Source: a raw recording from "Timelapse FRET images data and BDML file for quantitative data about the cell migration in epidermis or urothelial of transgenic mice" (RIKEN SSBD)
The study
The authors use intravital two-photon imaging to compare cell movement in ear epidermis and bladder urothelium of anaesthetised adult mice expressing the ERK FRET sensor EKAREV. Tissue is unwounded, needle-wounded (skin) or laser-ablated (bladder); some wounded mice received the MEK inhibitor PD0325901 intravenously during imaging.

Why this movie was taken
It is one of several recordings of unwounded ear epidermis, in a set tied by file name to tracking of nuclear displacement. No wound or drug is recorded. Grey is the CFP channel alone, excited at 840 nm; it is not a ratio, so brightness does not report ERK activity. The label looks cytoplasmic with dark nuclei (EKAREV-NES, inferred), although the archive lists the nuclear form. Single panel, 512 x 512 pixels, 0.517 µm/pixel; 82 frames about 10 min apart, 0 to 811 min (13.5 h). Each frame is one optical plane, apparently chosen from a z-stack; focus varies, so the layer in view and brightness can change for optical reasons. Frames are not aligned, so whole-field jumps can be animal or stage motion. One misplaced frame was put back in order. Lightly smoothed, fixed contrast, gamma 0.7. Structures in the frames are not labelled.

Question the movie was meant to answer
How much, if at all, do cells in unwounded ear epidermis change position over these hours, apart from whole-field motion?

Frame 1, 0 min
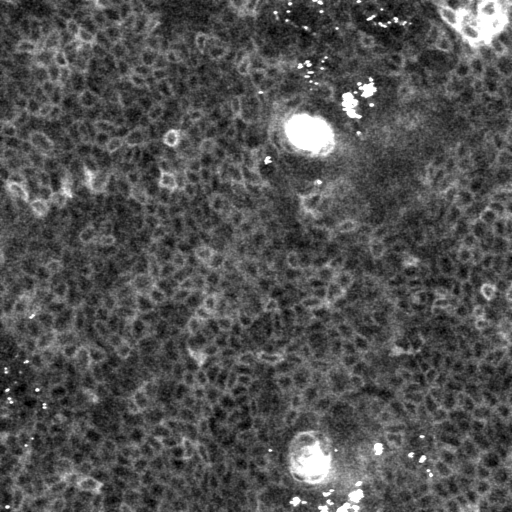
The living ear epidermis is a continuous sheet of keratinocytes. Each cell here appears as a ring of sensor-bearing cytoplasm around a dark nucleus, which fits a nucleus-excluded EKAREV. The closely packed profiles, roughly 8 µm across, suggest that much of this plane lies in or near the basal layer, though patches probably cut through other depths.

In skin generally, basal cells grip the basement membrane through hemidesmosomes and each other through desmosomes and adherens junctions. They divide and send daughters upward, so the barrier renews over days while staying sealed. Near wounds, other work shows ERK activity spreading through such sheets and accompanying collective migration. This unwounded tissue tests the baseline: do cells drift, swap neighbours or leave the layer over 13.5 h when nothing calls them to move?

At this moment the sheet looks intact, with no gap and no common elongation that would hint at directed migration. Two very bright ovals, about 20–25 µm wide, are probably hair shafts in their follicle openings, with curved bands of tissue around them. They, and a few keratinocytes brighter than their neighbours, offer reference points for separating cell rearrangement from movement of the whole ear. The intense granules are probably autofluorescent material, and the bright cell cluster at one corner may be glandular. One frame cannot yet show motion.

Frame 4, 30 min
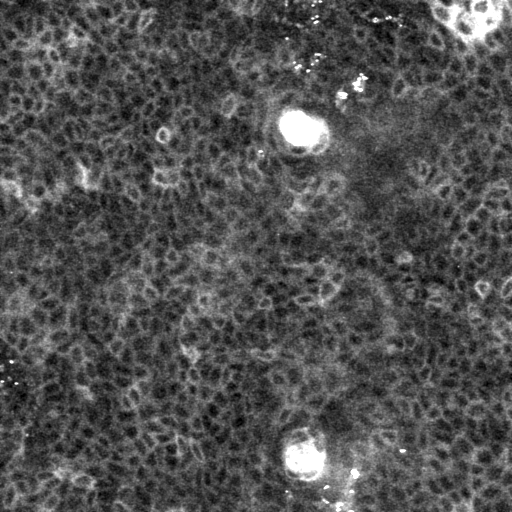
The keratinocytes are holding their places. Over these 30 min the recognisable bright cells, both presumed hair shafts and the glandular-looking cluster all move the same way by roughly 3-4 µm, less than half a cell width. Because the hairs move with the cells around them, this is most likely the whole ear shifting rather than migration. The remaining differences of about 1 µm are too small to call crawling, and I can follow no neighbour exchange or division.

Such stability fits a resting sheet in which cell-cell junctions and basement-membrane anchorage outweigh any local pulling, although the movie does not show those adhesions directly.

Many cell rings are now crisper, some cells have become visible beside the upper follicle, and several intense granules have faded or gone. The optical plane has probably settled slightly deeper, so these cells need not have arrived or switched on the sensor. The granules may therefore lie more superficially, perhaps in cornified material.

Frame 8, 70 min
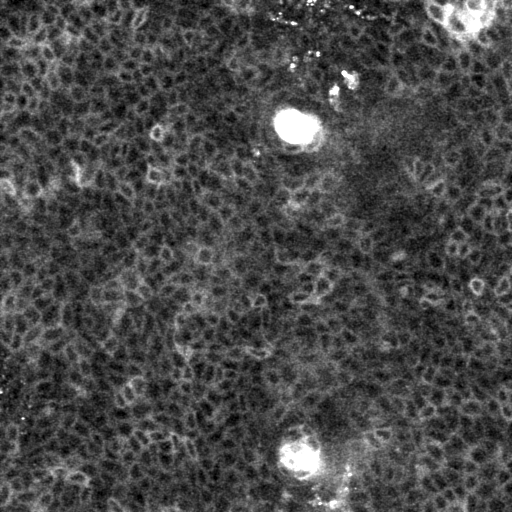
The keratinocytes still keep their neighbours, so the sheet is behaving as a stable tissue rather than a migrating one. Isolated bright cells, the pair just below one of them and both presumed hair shafts drift together by about 3 µm over 40 min, gradually and in the same direction as before. Whole-ear or stage motion explains this best; the differences left between structures, roughly 1 µm or less, do not show crawling.

One larger bright ring beside the upper follicle does drop out of view, mostly within the first 10 min, and its surroundings show no gap or converging neighbours. In adult mouse epidermis, the shape changes of a basal cell leaving its layer take about 36 h (PMC9729105), so a small change in optical plane is far more likely than a cell leaving. Fading granules and altered outlines elsewhere fit this too.

Resting junctions and matrix anchorage probably still hold cells in place. I cannot confirm a division, but one sampled plane could miss vertical events.

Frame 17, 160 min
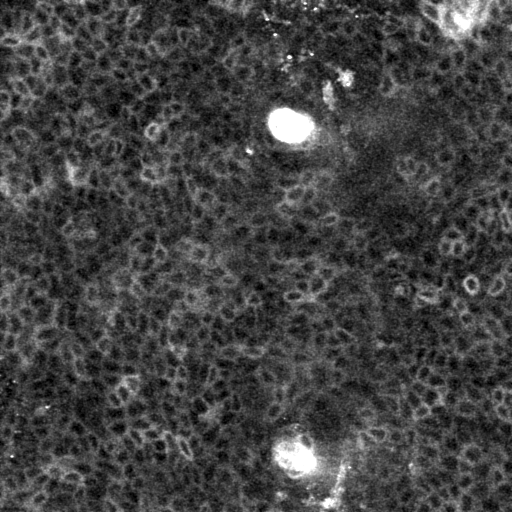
The keratinocytes remain in the same neighbourhoods, so this resting sheet still shows no sign of migration. Over 90 min the two isolated bright cells, both presumed hair shafts and the small cluster in mid-sheet all shift together by about 3 µm. The drift is gradual and has slowed to less than half its earlier rate. Hairs and epidermis moving as one again point to the whole ear or stage settling; the roughly 1 µm differences between structures do not show cells crawling past each other.

The left-hand bright cell, a plain ring until now, shows a thin straight process about 15 µm long at 120-130 min, running between neighbouring cells; by 160 min it is no longer distinct, while the cell body stays put. This cell may therefore not be a keratinocyte: a resident dendritic cell, such as a Langerhans cell or dendritic epidermal T cell, could extend and retract such an arm. A process passing through the optical plane would look similar.

Cells beneath the upper follicle become clearer rings, and a streak beside that follicle is brightest around 120 min and then fades. With no gap opening nearby, this fits a shifting plane better than cells arriving or leaving. Keratinocytes probably stay put because junctions and matrix anchorage balance their local tensions.

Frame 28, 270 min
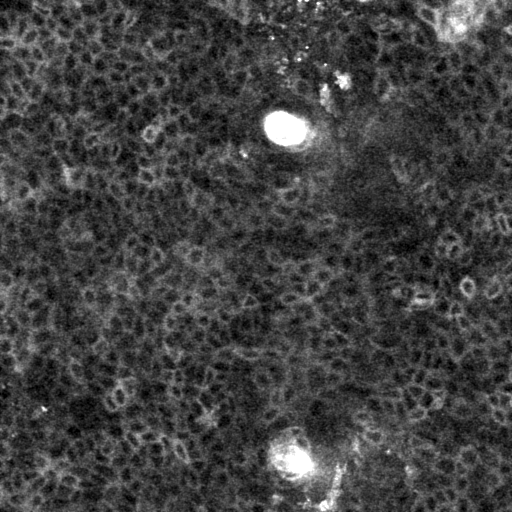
The resting keratinocytes still keep their neighbours, so four and a half hours have brought no visible migration. The isolated bright cells on both sides of the sheet, the elongated bright cell at lower left and both presumed hair shafts all shift the same way by about 2-3 µm over 110 min. The shared path has turned and is slower than before, and hair and epidermis turn together, as expected if the ear or stage is still settling. Differences below about 1 µm do not show crawling.

The clear rings beneath the upper follicle and in the small group beside it grow indistinct again, with no gap or crowding. This supports a shifting optical plane over cells leaving.

A flattened profile near the right-hand bright cell closes to a narrow bright bar at 180-190 min, shows its slit-like dark nucleus again by 200 min and then stays brighter than it was at 160 min. The quick return suggests a plane grazing the edge of a flat cell, though some reshaping is possible; I see no separating daughters to indicate division. Stable junctions and matrix anchorage probably still dominate.

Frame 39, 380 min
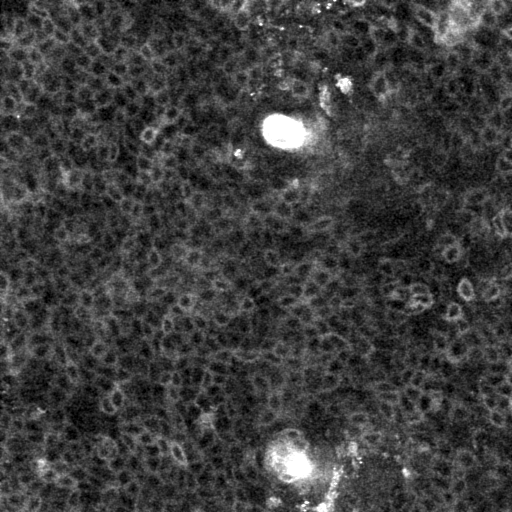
The keratinocytes still hold their neighbourhoods after more than six hours, so the resting sheet shows no lateral migration. Both presumed hair shafts, the isolated bright cells on either side and the elongated cell at lower left again shift together, by only about 1-2 µm over 110 min. The shared drift keeps slowing, which suits an ear or stage settling.

The left-hand bright cell shows its process again, from about 320 min, reaching between neighbours whose nuclei stay in place. Reappearance from the same side of the same cell makes a dendrite of a resident immune cell more plausible, though a keratinocyte edge entering the plane is not excluded. The bright cell just below it fades gradually and is hard to recognise by 380 min, with no gap left behind; a depth change is more likely than a completed exit.

The flat profile near the right-hand bright cell keeps its slit-like nucleus while a second flattened ring sharpens beside it, making a stack. Both outlines emerge without separating daughters, so a changing optical plane explains this better than division. The glandular-looking cluster also dims more than the rest of the sheet, which fits a tilt or depth change. Junctions and basement-membrane anchorage probably still restrain lateral movement.

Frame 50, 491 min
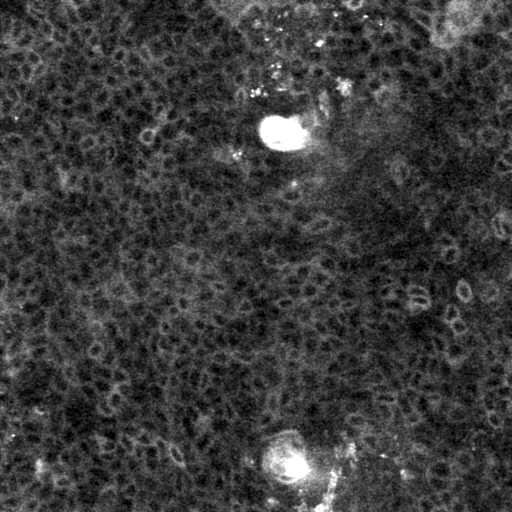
The resting keratinocytes still keep their neighbours after more than eight hours, and the sheet shows no migration. Over 110 min both presumed hair shafts, the isolated bright cells on either side and the elongated cell at lower left all shift the same way by only about 1-1.5 µm. Hair and epidermis again move together, so the ear or stage has nearly settled; the remaining differences, well under 1 µm, do not show crawling.

The process of the left-hand bright cell remains, but its length and outer end change between successive views, while the cell body and nearby nuclei hold still. That suits a sedentary cell probing between keratinocytes.

Near the right-hand bright cell, a faint ring beside its lower neighbour sharpens, making a clear pair. Both profiles were already present at 380 min, so this is not evidence of division. The stacked rings nearby also stay together while an adjacent one fades.

Granules near the upper hair brighten in the later part of the interval. If they are superficial, as suspected, the plane may have moved slightly outward there, which could also explain the altered rings. Junctions and matrix anchorage probably still limit lateral movement.

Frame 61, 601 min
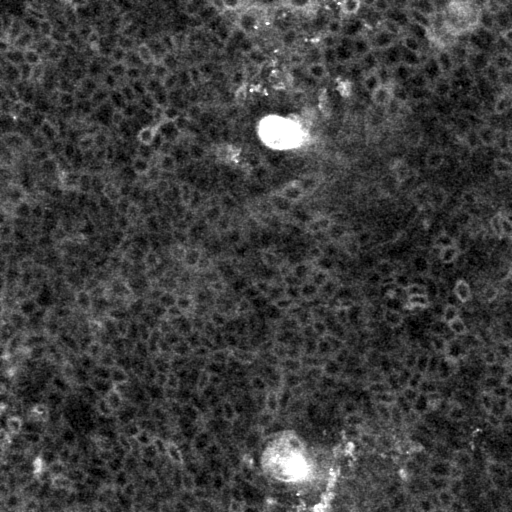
The resting keratinocytes keep their neighbours through ten hours, and the sheet still shows no migration. Over 110 min the hairs, the isolated bright cells on both sides and the pair at right shift together by only about 1 µm or less. The ear or stage is almost still, and these small differences do not show crawling.

The most active cell is the left-hand bright one. Its process is straight and about 13 µm long near 530 min, forked by 540 min, then bends and re-forks over the next hour, while the nuclei it passes between stay where they are. This speed and the attachment to one sedentary body favour an immune-cell dendrite over a keratinocyte edge entering the plane. Langerhans cells in mouse ear are sessile and occasionally move their dendrites (PMC2583051); dendritic epidermal T cells also form new dendrites over minutes to tens of minutes (PMC6023976). The sensor does not tell these cell types apart.

At the upper edge, bright rings sharpen and the area brightens while the rest of the sheet does not; a bright ring also appears near the lower-left margin. The elongated lower-left cell blurs. With almost no lateral drift, these changes most likely come from a tilt or change of plane. I see no gap, crowding or identifiable division.

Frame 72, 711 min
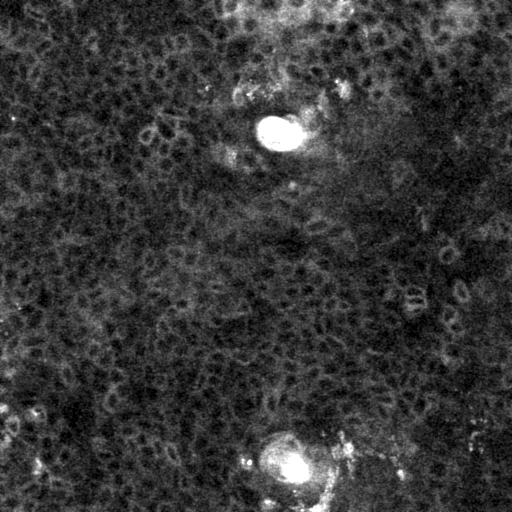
The resting keratinocytes still keep their neighbours after nearly twelve hours, and the sheet shows no migration. Both presumed hair shafts, the left-hand bright cell, the right-hand bright cell and the stacked rings beside it move about 1 µm or less over 110 min, so the ear or stage is almost still and no crawling shows above that.

The left-hand bright cell reshapes its process again: it hooks around a neighbouring nucleus near 680 min and becomes a thin arc by 700-711 min, while its body stays in place. The arc follows the borders of several dark nuclei, as a dendrite squeezed between keratinocytes would; keratinocyte edges in the plane could contribute. The cell type remains unidentified.

The bright patch at the upper edge keeps growing and includes rings about 9 by 12 µm, larger than most cells in the sheet. They may be suprabasal or follicle-associated cells coming into the section.

Between 691 and 711 min widely separated structures change together: granules sharpen around both follicles, a bright spot outshines the ring beneath the upper hair, and the right-hand pair dims. Such simultaneous change fits a shift in plane better than local cell exit. I see no gap, crowding or identifiable division.

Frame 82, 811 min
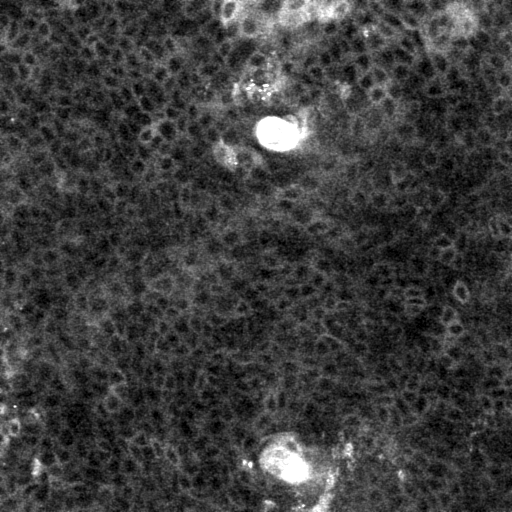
The keratinocytes I can follow end the 13.5 h among the neighbours they started with. Over the last 100 min the isolated bright cells, the right-hand pair and the surrounding sheet move by about 1 µm or less. The drift, roughly 15 µm in total and shared by hair and epidermis, is best explained by the whole ear or stage settling. Across about three quarters of the sheet, cells are within 2 µm of where that shared drift would put them. Around the upper follicle and toward the upper right, groups of neighbours have slowly shifted about 3-6 µm further, at under 0.5 µm per hour. That could be gentle tissue deformation, or sloping tissue cut at a changing depth; it does not look like single cells crawling.

The lower member of the right-hand pair becomes a clear ring again while the stacked rings and the granules by the lower follicle dim, so its earlier dimming was not exit. The upper-edge patch of larger, bright cells is now at its brightest, which suggests the plane there has changed depth or tilt.

The process of the left-hand bright cell is forked at 740-780 min and shorter by 811 min, its body still fixed. An immune-cell dendrite remains the better reading. Adhesion probably holds the keratinocytes in place, but dimmer cells and slow upward exit could escape this single plane.

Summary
Unwounded ear epidermis behaves as a stable keratinocyte sheet over these 13.5 h. In skin generally, junctions and basement-membrane anchorage hold such cells in place while basal divisions and upward exit renew the layer. The movie shows the stability but neither the adhesions nor, identifiably, a division or exit. Exit would be hard to catch: in adult mouse the shape changes of delamination take about 36 h (PMC9729105).

At 0 min the sheet is intact, with sensor-bearing cytoplasm around dark nuclei and two presumed hair shafts. Hairs and trackable cells then shift together by about 13-16 µm net, some 3 µm per 30-40 min at first. Most of this is done by 380 min, and by 601 min the drift is about 1 µm or less per 100 min. The path bends, most clearly after about 160 min. Whole-ear or stage settling explains this best.

Followed cells keep their neighbours to 811 min. Rings and granules appear and fade, often reversibly and with no gap or crowding, mostly as expected from a changing or tilting plane. The most active cell is the left-hand bright one: its body stays put while a process comes and goes and rebranches.

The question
Most keratinocytes change position very little beyond whole-field motion. The isolated bright cells on opposite sides stay about 182 µm apart to within 1.5 µm, and over about three quarters of the sheet cells end within 2 µm of the shared drift. Around the upper follicle and toward the upper right, neighbouring cells together shift a further 3-6 µm, gradually over the whole recording (under 0.5 µm per hour). This may be slow deformation, or sloping tissue cut at a changing depth. The other two unwounded recordings show similarly small local shifts, mostly below 2 µm in one and 2-5 µm in the other.

The movie answers partly: fairly clearly against sustained migration of individual cells, but not for vertical movement, division or the many dim cells. Shared tissue migration cannot strictly be separated from ear motion.

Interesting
1. The left-hand bright cell shows a process about 15 µm long at 120-130 min, loses it by 160 min, and from about 320 min carries one that forks, hooks and shortens within 10-20 min while nearby nuclei stay fixed. A similar ring with a long process appears in another recording of this set. A Langerhans cell, which is sessile with occasionally moving dendrites (PMC2583051), or a dendritic epidermal T cell (PMC6023976) fits better than keratinocyte edges crossing the plane. Moderate confidence that it is an immune cell, low on which; so this reference cell may not be a keratinocyte. An immune-cell reporter with full z-stacks would decide.

2. The bright cell just below it fades gradually and is no longer recognisable by about 380 min. It may have moved upward, but a local depth change is at least as likely. Low confidence; depth-resolved tracking with a basal marker would test exit.

3. From about 490 min a patch at the upper edge roughly doubles in brightness and shows rings larger than the surrounding cells. Suprabasal or follicle-associated cells coming into the plane are likeliest. I am fairly sure of the change, not its cause; z-stacks with keratin 14/keratin 10 staining afterwards would help.

4. Near the right-hand bright cell, stacked flattened rings stay together from 380 to 811 min, brighter than most neighbours until they dim after about 740 min. They could be related cells, or cells differing in sensor level, differentiation or depth. Sparse lineage labelling would help.

